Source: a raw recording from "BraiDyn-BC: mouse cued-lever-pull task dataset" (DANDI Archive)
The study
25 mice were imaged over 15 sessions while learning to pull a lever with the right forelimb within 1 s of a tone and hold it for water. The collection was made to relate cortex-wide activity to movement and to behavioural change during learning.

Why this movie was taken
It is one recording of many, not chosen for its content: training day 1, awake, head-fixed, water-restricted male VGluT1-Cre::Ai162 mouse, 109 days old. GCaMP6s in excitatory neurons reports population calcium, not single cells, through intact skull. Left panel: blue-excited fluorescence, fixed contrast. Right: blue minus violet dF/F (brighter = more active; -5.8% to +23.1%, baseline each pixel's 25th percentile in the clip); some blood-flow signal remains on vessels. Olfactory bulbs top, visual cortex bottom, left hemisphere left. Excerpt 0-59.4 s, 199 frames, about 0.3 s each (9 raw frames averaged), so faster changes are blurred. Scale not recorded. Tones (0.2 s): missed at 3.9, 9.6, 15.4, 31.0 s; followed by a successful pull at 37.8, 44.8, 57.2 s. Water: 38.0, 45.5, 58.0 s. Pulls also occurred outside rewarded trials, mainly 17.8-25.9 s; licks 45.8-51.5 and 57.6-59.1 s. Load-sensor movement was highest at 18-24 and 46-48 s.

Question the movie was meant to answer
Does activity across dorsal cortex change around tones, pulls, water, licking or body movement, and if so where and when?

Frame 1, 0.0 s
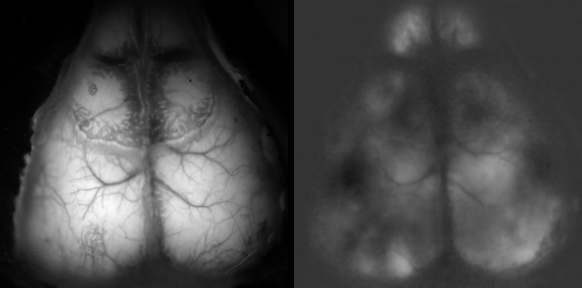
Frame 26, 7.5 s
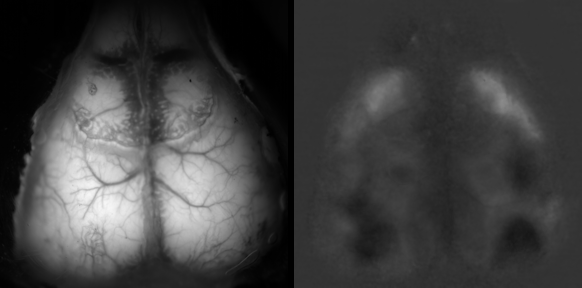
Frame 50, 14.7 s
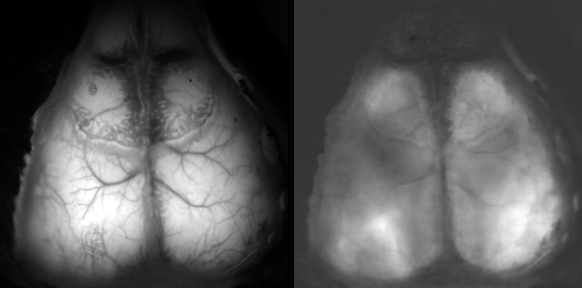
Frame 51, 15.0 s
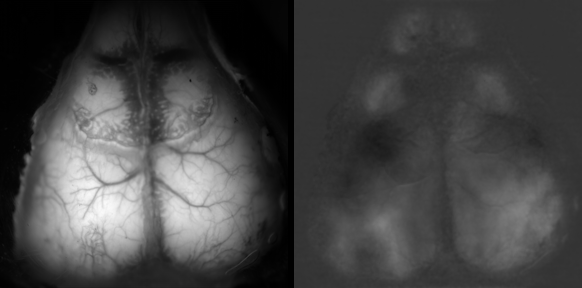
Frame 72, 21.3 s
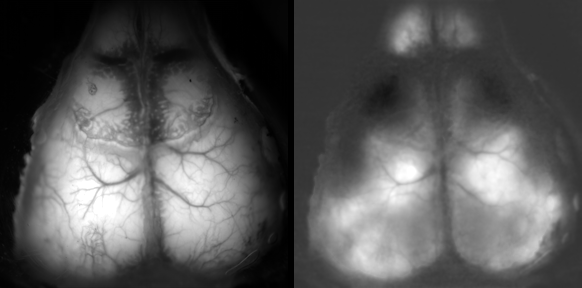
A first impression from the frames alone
Excitatory cortex repeatedly surges and collapses on both sides about every 1-2 s while gross movement is low. Frames and notes: brief surges, many of them wide, recur before 15 s and from 32.4 to 43.5 s, including 14.7 and 34.5 s with no pull, lick or tone just before. They give way to sustained activity during the long pulling bout. Established knowledge: quiet waking has large synchronized slow fluctuations, and some GCaMP6 lines show abnormal brief events. Inference: a shared thalamocortical or neuromodulatory drive is likeliest. The spatial weighting changes from surge to surge, which fits a single stereotyped pathological event less well but does not exclude one.

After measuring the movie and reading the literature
Quiet mouse cortex flares and fades in bursts
In one minute of one mouse, large areas of both halves of the cortex brightened and faded together 20 times at irregular intervals, with 12 of the 15 briefest flares falling in low-movement periods, much as is already known for calm awake mice.

The decisive tests come first. Pupil, whisker and face video, LFP and 30-Hz frames are not available here, so arousal as the cause, epileptiform events and the direction of drive are untested. The test that could be run, whether surges prefer low movement, is significant in 1 of 6 movies.

What is seen is solid. In one minute the dorsal cortex of mouse #51 brightened 20 times by at least 4%, up to 14%, usually collapsing within about two 0.3-s frames; both hemispheres rose in 20 of 20 events. The cited frames at 14.7, 34.5 and 40.8 s are right. Violet fluorescence rose by half as much as blue in 0 of 20, and image shift was below 0.1 pixel, so this is calcium rather than blood, motion or lamp. During pulling at 18-24 s, fast fluctuation drops from 3.2 to 0.7 while medial patches stay raised by 16-18%; these windows were picked after seeing the trace.

Twelve of 15 sharp surges fell at below-average movement, against 58% of time (p 0.11). The same mouse at rest is clearer: 19 of 20 (p 0.02). But mouse #87 shows no preference (6 of 12), #48 and #116 have too few, and day 3 contains no strong movement, with a slightly positive load correlation. Six of 17 low-movement bins lack a sharp surge, and 26.4-31.5 s is quiet yet mostly sustained. Nor is there a 1-2 s beat: 6 of 14 intervals fall in that range and CV is 0.97.

Could processing make it? The percentile baseline and display scaling cannot create bilateral jumps that are present in the blue channel. Averaging nine frames blurs events, hides narrow spikes and can alias: 2.5 Hz would appear near 0.8 Hz at 0.30 gain. Interval estimates are therefore provisional, while 10% surges spanning at least two frames (12 of 15) are unlikely to be aliasing alone. A one-minute excerpt cannot give a session-wide rate.

The likeliest account for mouse #51 (65%) is ordinary low-arousal waking dynamics. Shahsavarani 2023 reports bilateral, random-phase fluctuations at rest, growing as arousal falls; Shimaoka 2019 and Jacobs 2020 agree. Nothing beyond examples in another line and task remains new. The source paper reports lower variability after pull onset and no aberrant events, citing a figure I could not see.

Interictal-like events stay open at 10%: same-mouse surges can rise by over 15% in a frame and big-event maps are moderately alike (r 0.63-0.74), but size is continuous, and maps of main sharp events range from r -0.68 to 0.90. A shared subcortical drive is untested.

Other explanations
1) GCaMP-line epileptiform (interictal-like) events, about 10%. For: 20/20 bilateral; single-frame rises up to 16-18% in the same mouse's day-3 and rest movies; rate above 0.1 Hz; 22/28 and 16/24 peaks of >=8% there; big-event maps moderately alike (median r 0.74 main, 0.68 day 3, 0.63 rest). In those two movies brief width is typical of big events, unlike #87 (a check plot). Against: prominence is continuous, with no separate tall, narrow cluster; 12/15 sharp main events have at least 2 frames above half height; maps of sharp events range from r -0.68 to 0.90; posterior peaks; none in 8/11 lines plus rarity outside Emx1-Cre;Ai93 in PMC5604087, which did not list Ai162; authors' statement. Unresolved at 0.3 s.

2) Drowsiness or micro-sleep: a version of the low-arousal account, about 25% as contributor (overlaps the 65%). For: day 3, no pulls or licks, ten missed tones. Against: main mouse pulls at 32.8 and 38.0 s amid surges.

3) Whisking, facial or small postural movements driving surges, about 15%. Untestable: load given as 2-s means only. #87, with surges during pulling and licking, favours a movement contribution in that mouse.

4) Aliasing of faster rhythms by 9-frame averaging, about 5% as main cause. 2.5 Hz would alias to 0.83 Hz at gain 0.30, and 3-6 Hz passes at gain 0.11-0.22; apparent intervals may be altered, but 10% surges would need much larger underlying oscillations.

5) Optical, motion or haemodynamic artefact, under 2% (0/20 violet).

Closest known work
Nearest: PMC10592480 (opened; Shahsavarani 2023). Same: awake head-fixed mice, cortex-wide calcium, bilaterally symmetric strong fluctuations in quiet rest, larger at reduced arousal, predominantly anterior-lateral frontal, random phase. Differs: jRGECO1a, wheel, five mice, pupil and whisking measured; here GCaMP6s, lever task, strong posterior-lateral weighting too. Left as new: only these examples in the VGluT1-Cre::Ai162 line and task; no new phenomenon.

PMC6510533 (opened; Shimaoka 2019). Same: ongoing widefield calcium and voltage activity without overt behaviour is largely bilateral. Differs: 2-7 Hz analysis before visual stimuli.

PMC7758730 (opened; Jacobs 2020). Same: low-frequency fluctuations are global and stronger before misses. Differs: 3-6 Hz, which this movie cannot resolve.

PMC5604087 (opened; Steinmetz 2017). Epileptiform events in GCaMP6 lines: similar amplitude and symmetry; defined by a separate narrow, stereotyped cluster.

PMC7758068 (opened; Turner 2020). Head-fixed mice often fall asleep; bilateral correlations highest in NREM. Haemodynamics and LFP, not calcium.

PMC12307678: source paper, opened.

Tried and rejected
1-2 s rhythm: rejected (CV 0.97 main, 0.96 day 3, 0.93 rest, 1.02 #48); AR(1) comparison found weak, inconsistent excesses at 0.26-1.09 Hz in all 6 movies, uncorrected for many frequencies. Tone locking: no excess in 3 of 3 movies tested. Equal violet events: 0/20 main, 0/28 day 3, 0/24 rest, 1/8 #116, 1/16 #48, 0/24 #87 reach half of blue. Lamp flicker, motion, saturation: rejected; fast bulb-cortex r is -0.03 main but 0.23 day 3 and 0.38 #87, so bulb independence is clean only in the main clip. Single stereotyped event: not supported in main. 'Every quiet period surges': rejected (6/17 low-load bins lack sharp surges). Papers on Ai162 hyperexcitability: none found in two searches.

